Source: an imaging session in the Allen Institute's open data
# One picture wins half the inhibitory cells in a patch of visual cortex, perhaps by resembling a blank screen

A mouse was shown eight natural pictures for an hour while 409 inhibitory neurons in its primary visual cortex were watched. More than half of the cells were most active with the same picture. That looks like a powerful stimulus, but the evidence points the other way. The cells stayed active in the gaps between that picture's flashes, and they became more active still when the pictures stopped at the end of the session. A plausible reading is that the other seven pictures hold these cells down and this one partly lets them go.

The session has a second peculiarity. The mouse was supposed to lick when the picture changed, and it did so on 2 of 311 chances. Its inhibitory cells signalled the changes all the same, and its running shows that it reacted to them. The hour therefore offers an unusually clean view of a visual change with no lick or reward attached.

## The circuit and the experiment

Cortical inhibition comes from several families of neurons. Parvalbumin (PV) cells inhibit the bodies of excitatory cells, and somatostatin (SST) cells inhibit their dendrites. VIP cells mainly inhibit SST cells, which inhibit them in return. A fourth family, including the neurogliaform cells, supplies about 90% of the inhibitory neurons in layer 1 (eLife 2023, PMC10581691). In this four-month-old female, inhibitory neurons of all families made the calcium indicator jGCaMP8s. Nothing in the recording tells the families apart, so any family name attached to a cell below is a guess.

Eight planes, each 400 µm across and lying 29 to 321 µm deep, were imaged about 11 times a second. They run from layer 1 to roughly the bottom of layer 2/3. Activity is given as ΔF/F, the percentage by which a cell's fluorescence exceeds its baseline. Zero means baseline and need not mean silence.

The mouse was at the training stage in which natural pictures are introduced, though how many days it had already seen them is unknown. A picture flashed for a quarter of a second every three quarters of a second, typically 12 times, and then another took its place. Licking promptly at the change earned water. After ten misses in a row, a change came with a free drop. The mouse ran on a disc for about 85% of the hour, at a median overall speed of 31 cm/s, and collected a free drop about every two minutes. No pupil or eye measurements were available.

## 1. Deep cells follow each flash, and shallow cells mostly do not

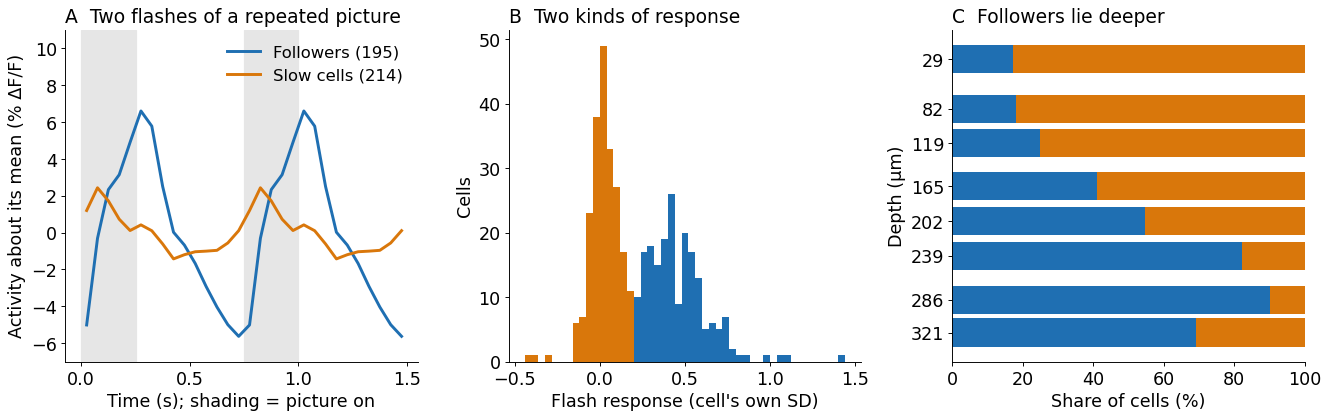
The cells fell into two groups by how they answered a repeated picture. In 195 cells, called followers here, calcium climbed throughout each flash, peaked about 0.28 s after its onset and fell during the gap. The typical swing was 12% ΔF/F. In the other 214, called slow cells, the swing was about 5% and was dwarfed by fluctuations lasting seconds. Relative to each cell's own fluctuations, response sizes formed two humps, and 97% of cells fell on the same side in both halves of the session.

The groups were layered. Followers made up 26% of cells down to 165 µm and 80% of cells from 239 µm downward. Between 82 and 165 µm, where the two kinds lay side by side, slow cells were also smaller, about 12 µm across against 13 to 14 µm.

The small rhythm of the slow cells had its own timing. Nearly half of them (98) began to rise late in the gap, before the next picture appeared, as did only 9 followers. The typical slow cell peaked within a tenth of a second of picture onset and then declined while the picture was still on. Both features depend on allowing for light from surrounding fibres, without which the count is 48 against 5 and the average decline largely disappears.

VIP cells are known to ramp up between familiar pictures and to be suppressed when the picture arrives (eLife 2020, PMC7043888). A reasonable guess is that the slow cells are VIP and layer 1 cells, and that the followers are PV and SST cells driven by their excitatory neighbours. The ramp need not be anticipation. Recovery from the inhibition left by the previous flash would look the same.

## 2. One picture raises most of the population for as long as it repeats

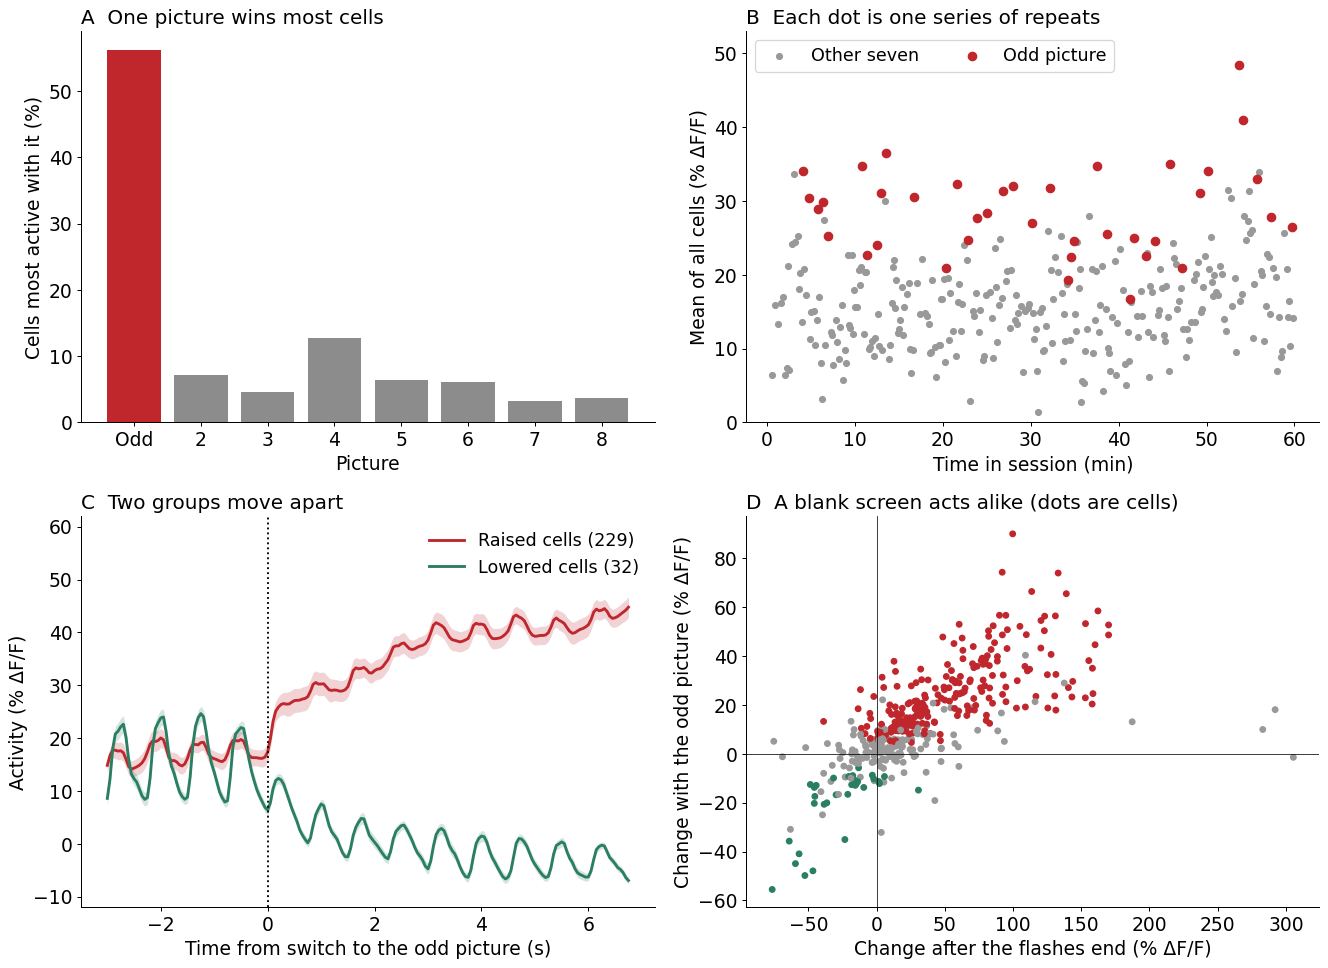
Averaged over flash and gap, 230 of the 409 cells (56%) were most active with one picture, called the odd picture here. The runner-up claimed 13%. The odd picture won 71% of slow cells and 39% of followers, and it lifted the mean of the whole population from 15% to 29% ΔF/F. The effect recurred from the first minutes to the last, across 38 separate series of that picture (panel B).

Cells that fluctuate together will share a favourite by chance, and with picture labels shuffled the leading picture typically took 32% of them. This preference was repeatable, however. Cells chosen for it in half of the series averaged 42% ΔF/F with the odd picture in the other half, against 16% with the remaining pictures.

Judged only by the jump at each flash, the odd picture won just 4% of cells. Instead, the 229 cells that it significantly raised stayed high throughout. At the very end of the gap, with no picture on the screen, they still stood at 41% ΔF/F, against 15% in the gaps between other pictures. Their calcium climbed to this plateau with a time constant of about 2 s and left it about as slowly. Spiking inferred from the calcium stepped up within the first flash, so much of the slow climb may be calcium accumulating under steady firing.

Running does not account for the effect. The odd picture won 48% to 56% of cells in every speed range from below 10 to above 40 cm/s. Nor does stray light from surrounding fibres, which brightened by 4% while the raised cell bodies brightened by 13%. The picture appears to set a sustained level of inhibitory activity that outlasts each flash.

## 3. A blank screen acts similarly, and a small group moves the opposite way

A clue to the mechanism came in the last 20 s of the recording, after the flashes had ended and the screen was presumably blank. The mouse kept running, at 22 cm/s. Of the cells raised by the odd picture, 96% rose again, reaching a mean of 72% ΔF/F. No equally long stretch of the task came close. Across all cells, the effect of the odd picture predicted the effect of the blank screen with a rank correlation of 0.78 (panel D).

Much of that match is not specific to blankness. The population also surged spontaneously during the other pictures, and the cells that rose most in those surges rose most on the blank (0.84) and with the odd picture (0.70). With this shared tendency allowed for, the match between odd picture and blank fell to 0.47. That still beat every equally long stretch of the other pictures (at most 0.38).

Meanwhile 32 cells (8%) did the reverse and were least active with the odd picture. Thirty of them were followers, and 20 lay at 239 µm or deeper. Each flash of any other picture raised them by about 13% to 16% ΔF/F, but the odd picture raised them by only about half as much. Their mean level sank from 17% to slightly below baseline, even as the tissue around them brightened. On the blank screen, 28 of the 32 fell too. They also sat low on the blank before the task, yet did not fall during spontaneous surges, which makes them the best evidence for the resemblance. Among followers as a whole, the odd picture gave the second weakest flash response of the eight.

Other work shows that VIP cells in this area favour low contrast and are suppressed by high contrast, while SST cells have the complementary preference (eLife 2020, PMC7591255). That suggests a mechanism. The odd picture may have little contrast in the part of the visual field served by this patch. It would then fail to recruit a set of SST-like followers, and the cells they normally inhibit would be released. On this view, the apparent favourite of most cells is the picture that suppresses them least.

Three observations limit that reading. The blank period after the task happened only once, and the rise began about 1.5 s before the final flash, so a burst of arousal may have contributed. The blank period before the task, when the mouse moved slowly, resembled the odd picture only modestly (0.43), and hardly at all with the surges allowed for (0.08). And while a given picture repeated, fluctuations of the lowered cells were unrelated to those of the raised slow cells (correlation near zero), whereas strong direct inhibition might have made them opposed. The two groups could simply receive different inputs. The pictures themselves were not available, so their local contrast remains a guess.

## 4. The cells are broadly tuned, yet together they name the picture all hour

These neurons were far from sparse. Of the 195 followers, 150 responded to all eight pictures, though light from surrounding fibres may inflate that count. On a sparseness scale where 0 means equal inferred spiking for all pictures and 1 means spiking for only one, the median cell scored 0.20, and only seven cells exceeded 0.5.

Broad tuning was still dependable tuning. Nearly all cells distinguished among the pictures beyond chance. A cell's profile across the pictures in the first 20 minutes matched its profile in the last 20 with a median correlation of 0.86. Randomly mixed thirds of the session gave 0.92, so a little real drift occurred. Seventy percent of cells kept their favourite, or 49% when the odd picture was set aside. The followers' flash response shrank by about a fifth over the first half hour and then held.

The pattern of activity learned from the first 20 minutes identified the picture on more than 99% of single repeated flashes in the last 20. Slow cells alone achieved 95%, where chance is 12.5%. Inhibitory cells are thought to pool input from many nearby excitatory cells. A small, fixed bias in each cell's pool would yield this combination of weak selectivity and a reliable population pattern.

## 5. Missed changes register in the cortex and in the legs

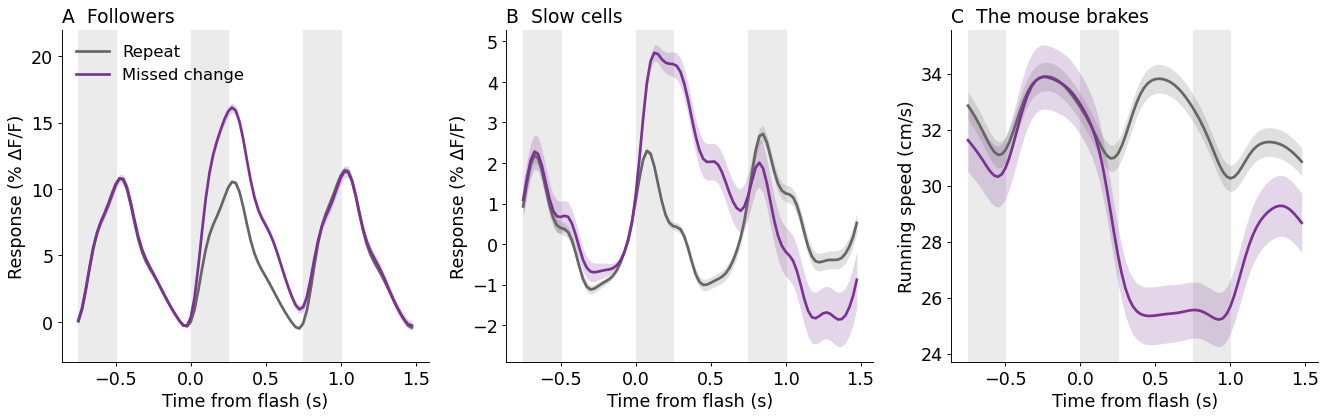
There were 282 changes with no lick or water nearby. At these, 290 cells (71%) responded more strongly than to the preceding repeat, and almost none responded less. The followers' response, averaged around its peak, grew from 8.5% to 13.5% ΔF/F. The slow cells' response grew from 1.1% to 4.5%, so cells that barely follow repeats do answer a new picture. Both groups showed the increase for all eight pictures, and it was gone by the next flash. On trials held out for testing, the population told a change from a repeat 90% of the time.

The mouse reacted too. Within a second of a missed change it slowed from 33.5 to 25.4 cm/s on average. After a repeat late in a series, when a change was equally due, it slowed by less than 1 cm/s. Braking appeared in every quarter of the session and depended on the incoming picture, ranging from almost nothing to 17 cm/s. Slowing by more than 10 cm/s followed 46% of missed changes and 25% of late repeats, so at least some misses were not failures to see. The mouse was also willing to drink, since it licked for every free drop. It may have learned to slow down and wait for water, or the braking may be an unlearned orienting reaction.

Braking did not produce the cortical signal. The extra neural response reached half its size by about 0.1 s, and the braking did so at 0.27 s. Followers responded about equally when the mouse braked hard and when it ran on (13.5% and 14.2% ΔF/F). Slow cells responded somewhat more with braking (4.9% against 3.5%). With the pictures and starting speed accounted for, the size of the population response did not predict how much the mouse slowed.

The simplest mechanism is adaptation. Inputs carrying the repeated picture weaken, and a new picture arrives through fresh ones. A drop that is complete after one flash fits this, and nothing here requires a computed prediction error. Whatever kept the mouse from licking, it was not a lack of change information in this patch of cortex.

## 6. Most inhibitory cells turn down when the mouse drinks or stands still

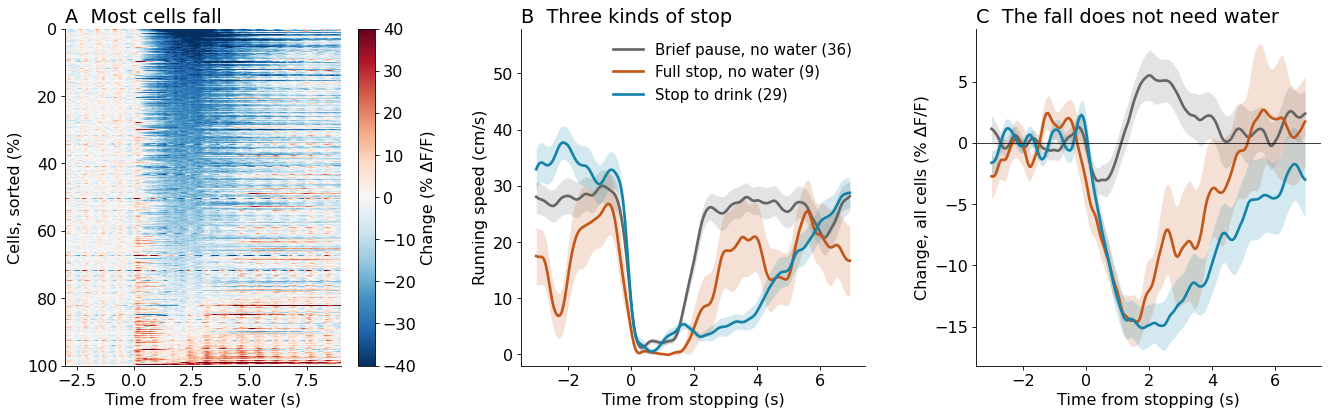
After the opening warm-up, 29 free drops arrived. The mouse stopped, began licking about 0.6 s after the drop, and typically finished about 4 s after it. Between 1.5 and 3 s after the drop, 319 cells (78%) were significantly below their earlier level and only 14 were above it. The population mean fell from 20% to 4% ΔF/F, and some fall occurred on 28 of the 29 occasions. It was deepest at 2 s and half recovered by 4.5 s. The followers' flash responses were nearly halved.

This was no seesaw between the two groups. The fall took in 85% of slow cells and 71% of followers, and even the cells lowered by the odd picture fell on average. Brain movement is an unlikely cause, because it brightens some cells and dims others, whereas here raw fluorescence fell in 98% of cells.

The fall did not need water. Locomotion excites many inhibitory cells in visual cortex (eLife 2016, PMC5030095), and nine times the mouse came to a full stop for at least 1.5 s with nothing to drink, six of them without a lick. Activity fell every time. About a second in, it was down 13 points of ΔF/F, much like the 14.5 during drinking.

Yet disc speed alone did not set the level. In 36 brief pauses, typically under 2 s, the disc kept shifting at 3 to 4 cm/s, as it did during drinking, but activity only dipped and was back within about a second. Away from water, speed explained 3% of the median cell's flash-to-flash variation, while the identity of the picture explained 16%. Activity changed little between a walk and a sprint.

Reward might have been expected to push the other way. In mice learning an auditory task, reward activated most VIP cells across the cortex, including visual cortex (eLife 2022, PMC9683790). Here the slow cells, the best candidates for VIP cells, showed no overall burst beyond their response to the picture change. A few dozen cells brightened briefly, but they tended to be those most sensitive to brain movement, so that signal is doubtful.

One guess is that this constantly running mouse stayed in an aroused state through its brief pauses and left that state only when it settled, to drink or to rest. A fall in the cholinergic or other modulatory drive that sustains inhibitory cells would then lower them all together. With no pupil record and so few full stops, the session cannot tell whether reward or licking adds anything of its own.

## What this patch of cortex suggests

In this one mouse, inhibition in the upper layers worked on two timescales. Deeper cells delivered a pulse with every picture. Shallower cells carried a level that lasted for seconds, highest with a blank screen or the odd picture. Both groups turned down when the mouse drank or stood still, and both marked a change of picture even when the mouse did not lick.

If the shallow cells are largely VIP cells, their high activity during weak stimulation would free excitatory dendrites from inhibition and raise sensitivity when there is little to see. If many are neurogliaform cells, the same activity would add inhibition instead. No excitatory cells were recorded, so the session cannot decide. The low-contrast guess does make a testable prediction: in cortex serving another part of the visual field, the odd picture should be whichever one is emptiest there.

